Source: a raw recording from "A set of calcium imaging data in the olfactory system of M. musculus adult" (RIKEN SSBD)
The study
In vivo two-photon GCaMP imaging of the adult mouse olfactory system, from sensory neurons to mitral/tufted (M/T) cells, comparing activity during nasal airflow and during odors at several dilutions.

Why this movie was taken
It is one recording of many, not chosen for what it shows, and may be uneventful. A living, tracheotomized mouse expresses GCaMP3 (brighter when calcium rises) in olfactory bulb M/T cells; that these are dendrites in glomeruli is inferred. Valeraldehyde 1:100 (inferred from the file label) is given for 12 s; onset at about 55 s is inferred, not recorded. Artificial sniffing, one cycle per 0.6 s (inferred). Both panels show the same 489 x 24 µm strip, 0.66 µm per pixel, enlarged 3x. Top: fluorescence, fixed contrast, lightly smoothed. Bottom: dF/F against the mean of 48-53 s, 4 µm blur: black no change, red +30%, yellow +80%, white +150% or more, blue -25%, cyan -50%. 255 frames, 0.110 s apart, each the mean of 3 scans, covering 48.0-75.9 s of an 81 s recording. No motion or bleaching correction; detector offset not subtracted. The narrow strip shows only part of each structure. "FOV2" probably means field of view 2; the meaning of "8" is unsure.

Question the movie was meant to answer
Does the calcium signal in this strip change around the odor period, and if so where, when and in which direction?

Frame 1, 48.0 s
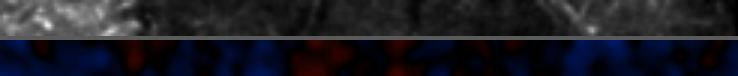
Mitral and tufted cells, the output neurons of the olfactory bulb, are being filmed before odor, probably through their dendritic tufts in glomeruli. Sensory neurons sharing one odorant receptor converge on a glomerulus and release glutamate onto these tufts, while local interneurons restrain both the sensory terminals and the tufts. GCaMP3 therefore reports calcium entering through synaptic receptors and voltage-gated channels, including during spikes that spread back into the dendrites. Artificial sniffing probably already supplies rhythmic input, since airflow alone can drive sensory neurons. Valeraldehyde will test which tufts are excited, suppressed or left unaffected.

At one end of the strip, a dense, bright tangle of processes is probably part of a glomerulus, with a sharp edge against dim neuropil. Near the other end, thin processes converge on a small bright spot, likely dendrites meeting or crossing. Brightness here also depends on how much GCaMP3 each structure holds, so it does not by itself mark activity.

The tissue is near its resting level: dF/F shows only weak, scattered patches, more slightly below baseline than above, and the bright tangle is itself slightly low. One frame cannot separate sniff-locked calcium from noise or small tissue movement.

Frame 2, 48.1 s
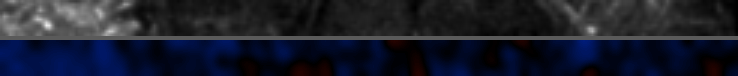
The tufts and surrounding neuropil remain near rest, with no sign of a distinct calcium event 0.11 s later. The dense tangle now lies slightly below its baseline across nearly its whole extent, including the edge patch that had been weakly positive. Its bright processes keep their shape and position but look marginally dimmer, so sideways movement is an unlikely cause here.

This could be calcium falling between sniffs: the interval is less than a fifth of the inferred 0.6 s cycle, and GCaMP3 typically takes several hundred milliseconds to decay, so a small, partial drop is plausible. However, the dim neuropil and the convergence of thin processes also drift slightly low. A dip shared by such different structures could equally come from a slight change in focus or from noise. Only a dip that recurs about every five to six frames would point to sniff-driven input.

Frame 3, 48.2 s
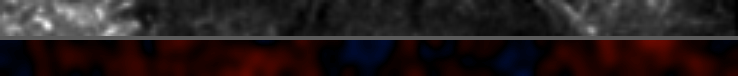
The tufts and neuropil have swung from slightly below baseline to slightly above it within one frame, still well short of a distinct calcium event. The tangle is now weakly positive except at its outermost end. So are the neuropil beside it and the tissue beyond the converging processes, while two patches between them stay low.

A new inspiration could do this: sensory input would depolarise many tufts almost together, and GCaMP3 can begin to brighten within about 0.1 s, faster than it decays. But weakly and strongly labelled structures rise alike. The thin process also stands out more along its length while the spot where it converges looks dimmer, as a slight focus shift or tissue pulsation from heartbeat could cause. One down-and-up swing cannot separate these. It does show that baseline brightness fluctuates by roughly ten percent, so an odor response must be larger, longer-lasting or confined to particular tufts.

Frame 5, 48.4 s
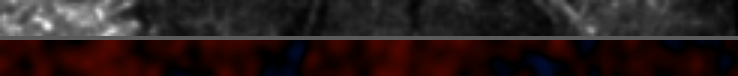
The tufts stay near rest, but the weak rise spread along the strip, peaked about 0.1 s after the last note and is now partly fading. It was strongest in the dense tangle, about 10% above baseline, including its outermost end, which had been low; the converging processes and the tissue beyond them brightened too, then fell back more completely than the tangle.

A low point near 48.1 s, a peak near 48.3 s and a partial decline fit one sniff-sized swing: airflow could drive sensory terminals to release glutamate, with GCaMP3 reporting the brief calcium entry and a slower fall. The tangle's larger swing is not evidence for stronger synaptic input there, because the detector offset left in the baseline shrinks percentage changes most in dim tissue. Since dim neuropil rose with it, tissue pulsation or out-of-focus light remains possible. If sniffing is the cause, the signal should dip again near 48.7 s and peak near 48.9 s.

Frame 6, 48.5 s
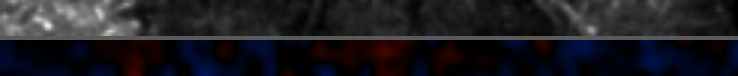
The rise has ended in the tufts, leaving them at or slightly below rest with no distinct calcium event. In the dense tangle, the outer part has crossed from weakly positive to weakly negative, while its edge against the neuropil stays slightly high. The converging processes and the tissue beyond them are also low, but dim neuropil midway along the strip remains weakly positive.

A between-sniff decline in calcium could contribute, as sensory input pauses and the tufts extrude or buffer calcium. Yet the tangle lost its whole rise within about 0.2 s of the peak, quick for GCaMP3, whose decay usually takes several hundred milliseconds, so a slight focus change or tissue pulsation may carry part of the swing. Noise is a poor explanation, because structures hundreds of micrometres apart rose and fell smoothly together over four frames. The slower fall midstrip argues against one uniform brightness change along the strip and would fit calcium clearing from tufts there. The low point may still deepen toward 48.7 s, so the real test remains whether the tangle rises again near 48.9 s.

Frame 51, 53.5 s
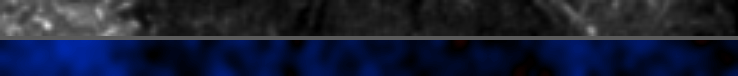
The tufts remain in their pre-odor state five seconds later, with the tangle and converging processes keeping their shape and place and no lasting calcium rise. The current dip, averaging about 11% below baseline in the tangle, is the low phase of a regular swing: the tissue was low at 52.9 s, above baseline along most of the strip at 53.2 s, and low again now. The swing has kept a 0.60 s period since the first frames, matching the inferred artificial sniff.

Rhythmic airflow could be making sensory terminals release glutamate onto the tufts each cycle, with calcium falling between sniffs. The midstrip neuropil nearer the tangle trails the tangle by about 0.06 s and other dim tissue leads it slightly, so the strip does not simply brighten and dim as one. However, the fractional swing is similar in most structures once detector offset is allowed for, and each rise vanishes within about 0.3 s, fast for GCaMP3, so tissue moving with the airflow probably contributes. Any odor response must outlast this cycle.

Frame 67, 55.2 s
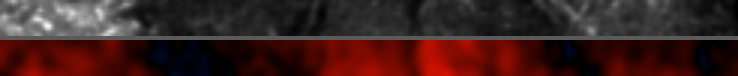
Mitral and tufted dendrites midway along the strip have probably begun responding to valeraldehyde. Tissue at or slightly below baseline at 55.1 s reaches roughly 15-20% above it one frame later, more than any earlier swing there. The rise fills two dim territories about 55 and 80 µm wide, and is strongest in the one farther from the tangle, just beside the dark gap, so that glomerulus may receive its input slightly sooner. Those sizes suit two weakly labelled glomeruli (median effective diameter in adult mice about 78 µm, PMC12686850), so my "dim neuropil" was probably too simple a label.

The likely cause is odor-activated sensory neurons releasing glutamate onto these tufts, opening calcium entry through receptors and voltage-gated channels. The timing supports this: the last weak rise peaked near 54.9 s, and a 0.6 s rhythm would put the tissue near its low phase now. The tangle also rises, by about 11%, while the converging processes and the tissue beside the tangle stay near baseline. Such patchiness, with structures holding position, argues against a shared focus shift. One frame cannot confirm a response; it must persist through the next cycle.

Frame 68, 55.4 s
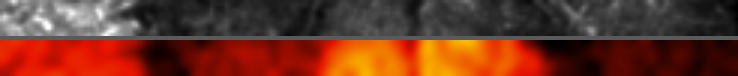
Mitral and tufted tufts in the two midstrip territories are now clearly responding, very probably to valeraldehyde. Their GCaMP3 signal has climbed from roughly 15-20% to about 45-60% above baseline in one frame, well beyond the pre-odor swings. The rise now fills both territories and is weaker at the dark gap between them, as expected if they are separate glomeruli with few labelled dendrites in the border.

The tangle rises in step, reaching about 30% nearly throughout with its processes in place, three times its pre-odor peaks, so its tufts are probably excited too, though proportionally less. Weaker sensory input, stronger local inhibition or a higher resting calcium could all explain the difference. Tissue between the tangle and the midstrip pair has risen to nearly 20%, while the tangle's border and the converging processes stay near baseline, which makes a shared focus shift unlikely.

This steep rise fits synchronous glutamate release during an inspiration, with calcium entry outpacing removal. Whether it lasts beyond one sniff remains untested.

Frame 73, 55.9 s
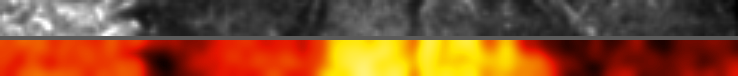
The odor response has outlasted its first sniff. Near 55.6 s tufts peak at roughly 90% above baseline in the midstrip territory nearer the tangle and at 70-80% in its partner; they sag to about 75% and 55-65% by 55.8 s and climb again now. The renewed climb starts about 0.6 s after the first, fitting a second inspiration that drives new glutamate release before calcium and slow GCaMP3 have recovered.

The tangle's tufts follow the same cycle at a lower level, reaching about 40%, falling to just over 20% and recovering. Tissue between the tangle and the midstrip pair has joined at about 30%. Its sharp step against the midstrip and the quiet tangle border suggest its own weakly driven dendrites, though out-of-focus light may add to it.

The converging processes fall back to baseline between the sniffs, then return about 10% above it, only slightly more than before odor. Because they dip with everything else, tissue motion may deepen the troughs, but it cannot explain the sustained, territory-specific rise.

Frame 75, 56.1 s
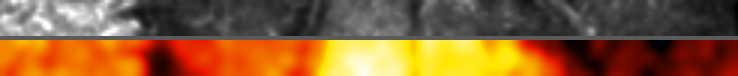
The second sniff's calcium is adding to what remained from the first. In the midstrip territory nearer the tangle, the tufts reach roughly 115-120% above baseline, nearly 150% at one spot, past their first peak of about 93%. Its partner climbs less, to 75-95%, perhaps reflecting different receptor input or local inhibition. Most of the rise comes in the first 0.1 s and then levels off, as expected if a brief burst of glutamate release drives calcium entry until removal catches up. GCaMP3's slow decay probably contributes to the summation.

The tangle's tufts also exceed their first peak, reaching about 50%. Tissue between them and the midstrip pair strengthens to about 45%, and its response extends closer to the tangle. The narrow border beside the tangle rises only about 10% between two strongly rising regions, so out-of-focus light alone is a poor explanation for that tissue's rise. Around and beyond the converging processes the sniff peaks are now about 14%, twice their pre-odor height, so these dendrites may be weakly excited too, although scattered light could produce so small a change. The strong response remains spatially selective.

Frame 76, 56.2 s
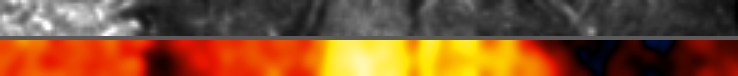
The second sniff's response has passed its peak, but the tufts remain strongly active. The midstrip territory nearer the tangle loses least relative to its rise and still averages roughly 105% above baseline, while its partner slips from 75-90% to 65-75%. The tangle's tufts fall from about 50% to 40%, and the tissue between them and the midstrip pair eases to just under 40%. Sensory terminals have probably slowed their glutamate release as the inspiration ends, so the tufts now remove calcium faster than it enters.

Not all of this drop need be calcium. Around and beyond the converging processes, where the response is weak at most, the signal also falls by about 5%, reaching baseline in places. That is within the pre-odor flicker, so it is not evidence of inhibition. Total fluorescence falls by a similar 5-8% in strongly active and barely active tissue, which suggests slight tissue motion may add to the decline. If the rhythm holds, the tufts should climb again near 56.5 s.

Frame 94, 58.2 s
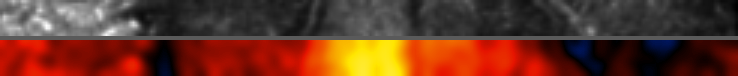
Tufts in both midstrip territories are holding a sustained odor response about three seconds after the inferred onset, but they are diverging. At 57.9 s the territory nearer the tangle again peaked near 115-120% above baseline and the tangle near 48%, much as in the second sniff. The partner had already fallen from peaks of 95% beside the dark gap and 78% farther out to 73% and 51%, losing a quarter to a third of its response within two seconds. Its sensory input may adapt faster, or local inhibition may restrain its tufts sooner. The nearer territory's terminals probably keep releasing glutamate with each inspiration, faster than calcium and GCaMP3 can fully recover.

The current frame is a trough. The nearer territory keeps about 80%, the partner 30-40% and the tangle about 20%. Total fluorescence has fallen by about 15-20% since the peak in responding tissue and about 10% around the converging processes, now back at baseline. Tissue motion may therefore contribute to this swing; the persistent elevation is the stronger evidence for odor-driven calcium.

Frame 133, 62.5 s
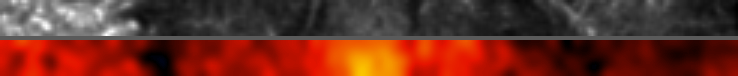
Tufts in both midstrip territories are still responding about seven seconds after the inferred onset, but more weakly. The territory nearer the tangle now peaks at roughly 85% above baseline, down from about 117% at 57.9 s, so its peak barely exceeds its trough at 58.2 s. Its partner has fallen further, from 73% to 50% beside the dark gap and from 51% to 30% farther out. The tangle loses least, from about 48% to 39%.

Odor should still be flowing, so this is probably adaptation. In other mice, habituation after prolonged odor largely reflects reduced sensory input (PMC4585128), while repeated odor pulses weaken mitral/tufted output more than sensory input (PMC8474650), so both the nose and bulbar circuits are candidates. The most strongly driven territory is not the one losing the largest fraction, so response strength alone does not set adaptation here. Bleaching alone is unlikely, because the tissue around the converging processes still swings about its baseline.

The rhythm continues: the tissue peaked at 62.1 s, bottomed at 62.4 s and is now rising again, though motion probably still contributes to this shared swing.

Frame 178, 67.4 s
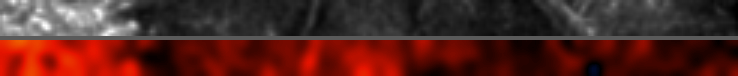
Tufts in the two midstrip territories are losing their odor response, probably because valeraldehyde has just stopped, about 12 s after the inferred onset. Adaptation had slowed: at 66.9 s the territory nearer the tangle still peaked near 70% above baseline, against about 86% around 62 s, and its partner at 30-40%. Both have since fallen steadily, to about 20% and 5-10%, without the usual next-sniff climb; the nearer territory halved in roughly 0.35 s.

Tissue motion cannot explain this, because the tangle and converging processes bottomed near 67.2 s and rebounded while the midstrip pair kept falling. Sensory terminals there have probably stopped releasing odor-driven glutamate, leaving the tufts to clear calcium while GCaMP3 decays over several hundred milliseconds.

The tangle instead swung from near baseline to about 27%, slightly below its last odor-period peak of 32-34% but well above its pre-odor peaks of about 10%. Its tufts may still carry odor-evoked activity or respond to residual odor, with the airflow-linked swing added on top.

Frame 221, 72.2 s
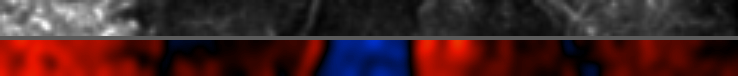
The two midstrip glomeruli have diverged about five seconds after the presumed odor end. All the responding tufts fell to near or below baseline by 67.9 s. Those nearer the tangle, formerly the most strongly driven, kept going and have stayed roughly 7-13% below baseline since about 69 s, an underestimate because detector offset dilutes changes in dim tissue. The partner's half beside the dark gap instead climbed again from about 68.1 s, peaking near 45% at 70.5 s, and still swings between about 15% and 40%; its other half reaches under 20%. The tangle rebounded with it, from about 5% at 67.9 s to nearly 50% at 70.0 s, matching its odor-period peak, and has eased only slightly. This delayed second rise resembles an off response.

A shared motion or focus artifact cannot easily do this, and bleaching cannot raise the partner. The pre-odor baseline probably included airflow-driven calcium, so adapted terminals may now release less glutamate onto the nearer tufts; in other mice, mitral/tufted suppression usually accompanies reduced glutamate input (PMC8059884), which makes local inhibition alone less likely. The rebound could reflect residual odor, recovered airflow drive or release from inhibition. A thin process bordering the suppressed tufts brightened at odor onset and stays 10-20% up, so it probably belongs to a differently driven neuron. The converging processes still hover about baseline.

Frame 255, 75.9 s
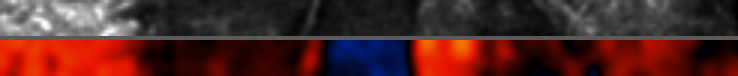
The midstrip pair is still split about 8.5 s after the presumed odor end. The glomerulus nearer the tangle stays roughly 7-11% below baseline through a whole sniff, with no clear recovery. Its partner's half beside the dark gap swings from about 14% to 38%, slightly less than at 72.2 s, and its far half stays under 15%.

The depressed tufts still follow the rhythm, but with a swing about a third smaller than before odor, and it no longer trails the tangle by its former 0.06 s. Losing the smaller, delayed part of the swing would fit lost airflow-driven calcium, leaving a component shared with the rest of the strip that may be tissue motion. Adapted sensory terminals or persistent inhibition could cause this; calcium imaging cannot say which. Tissue beside the tangle keeps its pre-odor swing, while the tangle swings from about 8% to 36% and is fading slowly.

The odor therefore strongly excited the midstrip pair, then left one glomerulus depressed and half of its partner, with the tangle, elevated when the clip ends.

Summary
Sensory neurons sharing a receptor release glutamate onto mitral/tufted tufts in each glomerulus; GCaMP3 reports the calcium that enters, and local interneurons limit it. From 48 to 55 s the tufts stayed near rest, with swings at a steady 0.60 s, probably airflow drive mixed with tissue motion. At 55.2-55.4 s, two midstrip territories, probably glomeruli, and the tangle responded abruptly. Successive sniffs summed, and near 56 s the territory nearer the bright tangle reached about 120% above baseline, its partner 75-95% and the tangle about 50%. All declined while odor continued, the partner fastest, to about 70%, 30-40% and 32% by 66.9 s, probably through adaptation. From about 67.1 s the midstrip signal fell quickly, presumably at odor end. By 69 s the nearer territory had settled about 10% below baseline, while from about 68 s the tangle and the partner's half beside the dark gap rose again, peaking near 50% and 45% around 70 s and fading only slowly.

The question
The calcium signal clearly rises around the odor period, strongest in the midstrip pair from 55.2 s to about 67.5 s (55.9 and 58.2 s against 48.0 and 48.5 s). The tangle also rises at odor onset, to five times its pre-odor peaks. Tissue between them rises less, and the region around the converging processes gains only about 10%, for about three seconds. After odor the direction splits: one glomerulus is depressed, its partner and the tangle elevated. Three other valeraldehyde trials of this field show the same onset, decline, undershoot and second rise. In each, the odor response begins at nearly the same point of the 0.60 s swing although onset time varies by almost half a second, so the swing follows the artificial sniff. Slow focus drift is a poor explanation for the split: the thin midstrip process brightens abruptly at odor onset, and the converging processes blur in this trial but not in every repeat that shows the split. Odor-evoked tissue movement is harder to exclude. Odor timing is inferred, and there is no blank trial.

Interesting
1. Neighbouring glomeruli have opposite aftereffects. The second rise is confined to about 40 µm of the partner beside the dark gap, although the odor excited it more widely, so it may contain two glomeruli or differently driven dendrites. Confidence is moderate to high for the pattern, since it repeats, and low for its cause. Volume imaging with a blank trial would exclude movement.

2. The glomeruli adapt at different rates. By 66.9 s sniff peaks had lost about 33% in the tangle, 42% in the nearer territory and 55-65% in the partner, with the partner losing at least as large a fraction as the nearer territory in every repeat. In other mice, habituation to prolonged odor was uniform across glomeruli and reflected reduced sensory input (PMC4585128), so local circuits may add the difference here. Confidence is moderate, since the detector offset and shared swing affect percentages. Imaging sensory terminals alongside the tufts, with and without GABA-B block, would test this.

3. The depressed tufts' sniff swing shrinks by about a third and loses its 0.06 s lag behind the tangle, suggesting odor temporarily removed their airflow drive. Confidence is low to moderate, because motion contributes to the swings. Pausing airflow before and after odor, while imaging a calcium-insensitive marker, would separate input from motion.

